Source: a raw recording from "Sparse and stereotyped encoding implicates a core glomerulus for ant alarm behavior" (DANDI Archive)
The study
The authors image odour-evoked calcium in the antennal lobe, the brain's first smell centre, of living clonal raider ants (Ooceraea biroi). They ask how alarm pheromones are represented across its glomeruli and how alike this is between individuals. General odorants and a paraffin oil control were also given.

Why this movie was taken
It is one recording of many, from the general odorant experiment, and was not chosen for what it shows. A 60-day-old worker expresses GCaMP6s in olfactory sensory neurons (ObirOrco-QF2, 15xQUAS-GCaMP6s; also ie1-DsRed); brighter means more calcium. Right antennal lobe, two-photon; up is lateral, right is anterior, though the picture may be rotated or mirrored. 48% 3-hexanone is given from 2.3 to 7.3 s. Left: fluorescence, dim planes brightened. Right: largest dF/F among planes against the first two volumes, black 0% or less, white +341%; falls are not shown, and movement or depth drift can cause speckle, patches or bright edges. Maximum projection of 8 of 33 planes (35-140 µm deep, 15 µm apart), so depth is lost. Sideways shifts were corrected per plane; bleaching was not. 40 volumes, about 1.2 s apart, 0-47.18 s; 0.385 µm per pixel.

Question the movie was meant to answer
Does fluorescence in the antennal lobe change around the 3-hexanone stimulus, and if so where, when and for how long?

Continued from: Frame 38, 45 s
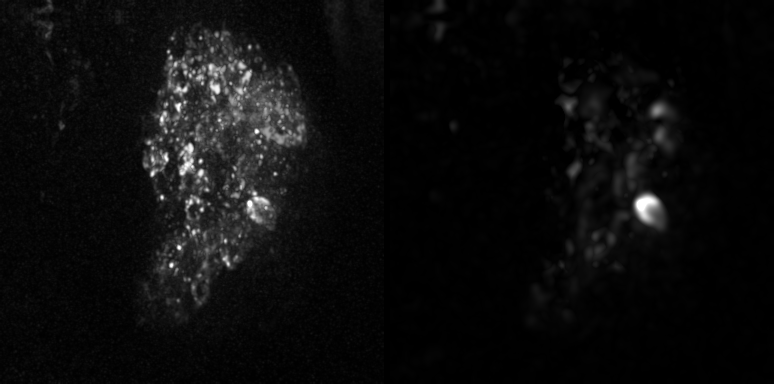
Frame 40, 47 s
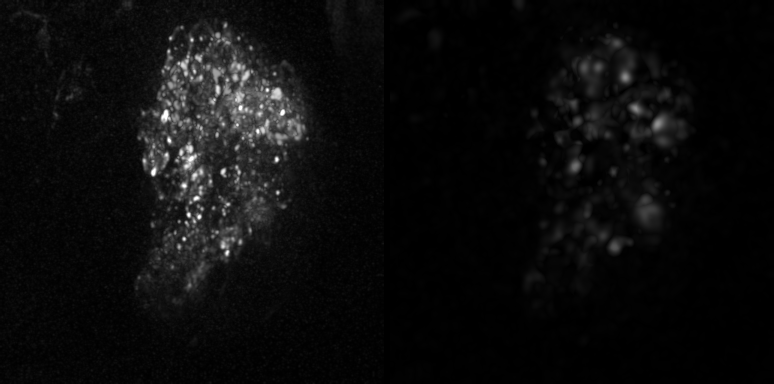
The narrow-end glomerulus has probably not recovered when the recording ends, about 40 s after the odour command ended. At 46 s the resting profiles matched those at 45 s and its signal eased only modestly, which could be slight calcium clearance but is within earlier swings. By 47 s it had collapsed to a weak, smooth patch and its bright rim had gone from the fluorescence. Resting profiles changed across the lobe in that step and speckle filled the broad part, so movement in depth explains the collapse better than sudden silencing, which GCaMP6s would report more slowly.

By the large smooth area, a compact spot with a patch below remains, so those terminals may still be above baseline. The small round spots in the broad part came with the speckle, as at 33 s, making late recruitment unlikely. The movie thus supports a lasting response in a few glomeruli, but leaves its true duration and size uncertain.

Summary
Olfactory sensory neurons carry odour signals from the antenna to the antennal lobe, where, in insects generally, axons sharing a receptor converge on one glomerulus. GCaMP6s reports calcium entering these axons as spikes drive transmitter release. At 0 s the lobe was at rest. Weak patches appeared at 4 s, and by 5 s two compact, glomerulus-like areas stood out, one in the broad part and one toward the narrow end. Both strengthened through 7 s, when weaker responders also emerged by the large smooth area and across the whole narrow end, including its tip. Signals outlasted the odour. The broad-part glomerulus was near its peak from 7 to 11 s, then declined steadily, reaching half by about 22 s and a faint patch at 45 s. The broad narrow-end signal peaked near 10 s and halved by about 17 to 22 s. The narrow-end glomerulus repeatedly returned to high values until 45 s, then collapsed at 47 s as the lobe shifted. The lobe moved in depth throughout, so its abrupt swings probably reflect changing planes rather than changing calcium.

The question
Yes, with limits. Fluorescence rises after odour onset in fixed places: strongly in two glomerulus-like areas, more weakly by the large smooth area and over much of the narrow end. The rise is doubtful at 4 s, convincing from 5 s, widest at 7 to 10 s, and outlasts the odour. Most of it fades over tens of seconds, while the narrow-end glomerulus shows little recovery: at two well-matched depths, 30 and 45 s, it is equally bright, whereas the broad-part one falls by more than half. Rings at the edge opposite the large smooth area are probably movement. A second 3-hexanone trial in this ant raised the same places, narrow end included, whereas an isopropanol trial with similar movement did not raise the narrow end or its glomerulus. This supports an odour response over movement, although no paraffin oil trial was available. Depth drift leaves true amplitudes and the number of glomeruli uncertain. Broad 3-hexanone responses are known in this species, especially in young workers (PMC11265976).

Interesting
First, the narrow-end glomerulus stayed bright for almost 38 s after the odour command ended, probably longer than GCaMP6s decay alone explains. Lingering 3-hexanone or lasting receptor current could sustain it; fly sensory axons also show prolonged calcium after some odours (PMC5960692), though on shorter scales than this. I am fairly sure it persists, but unsure why. Measuring odour clearance with a photoionisation detector, lowering the dose and recording from sensilla would separate these causes.

Second, the broad-part glomerulus recovered sooner, as shown by matched views at 19 and 27 s and at 30 and 45 s. Unresponsive terminals barely dimmed, so bleaching explains little. Receptors may differ in odour affinity or adaptation, or presynaptic inhibition may differ. Confidence in the difference is moderate to high, in its cause low. Repeated trials with fast volumes, three-dimensional registration and GABA receptor blockers would test it.

Third, signal in the narrow-end glomerulus was often strongest along one side of its rim. In honeybees, sensory axon branches lie mainly in the outer regions of glomeruli (PMC4148592), so active terminals may concentrate there. I am fairly sure of the pattern but not its cause, since the sampled depth, resting calcium or indicator density could contribute. Finer depth sampling with a membrane or synaptic marker would help.

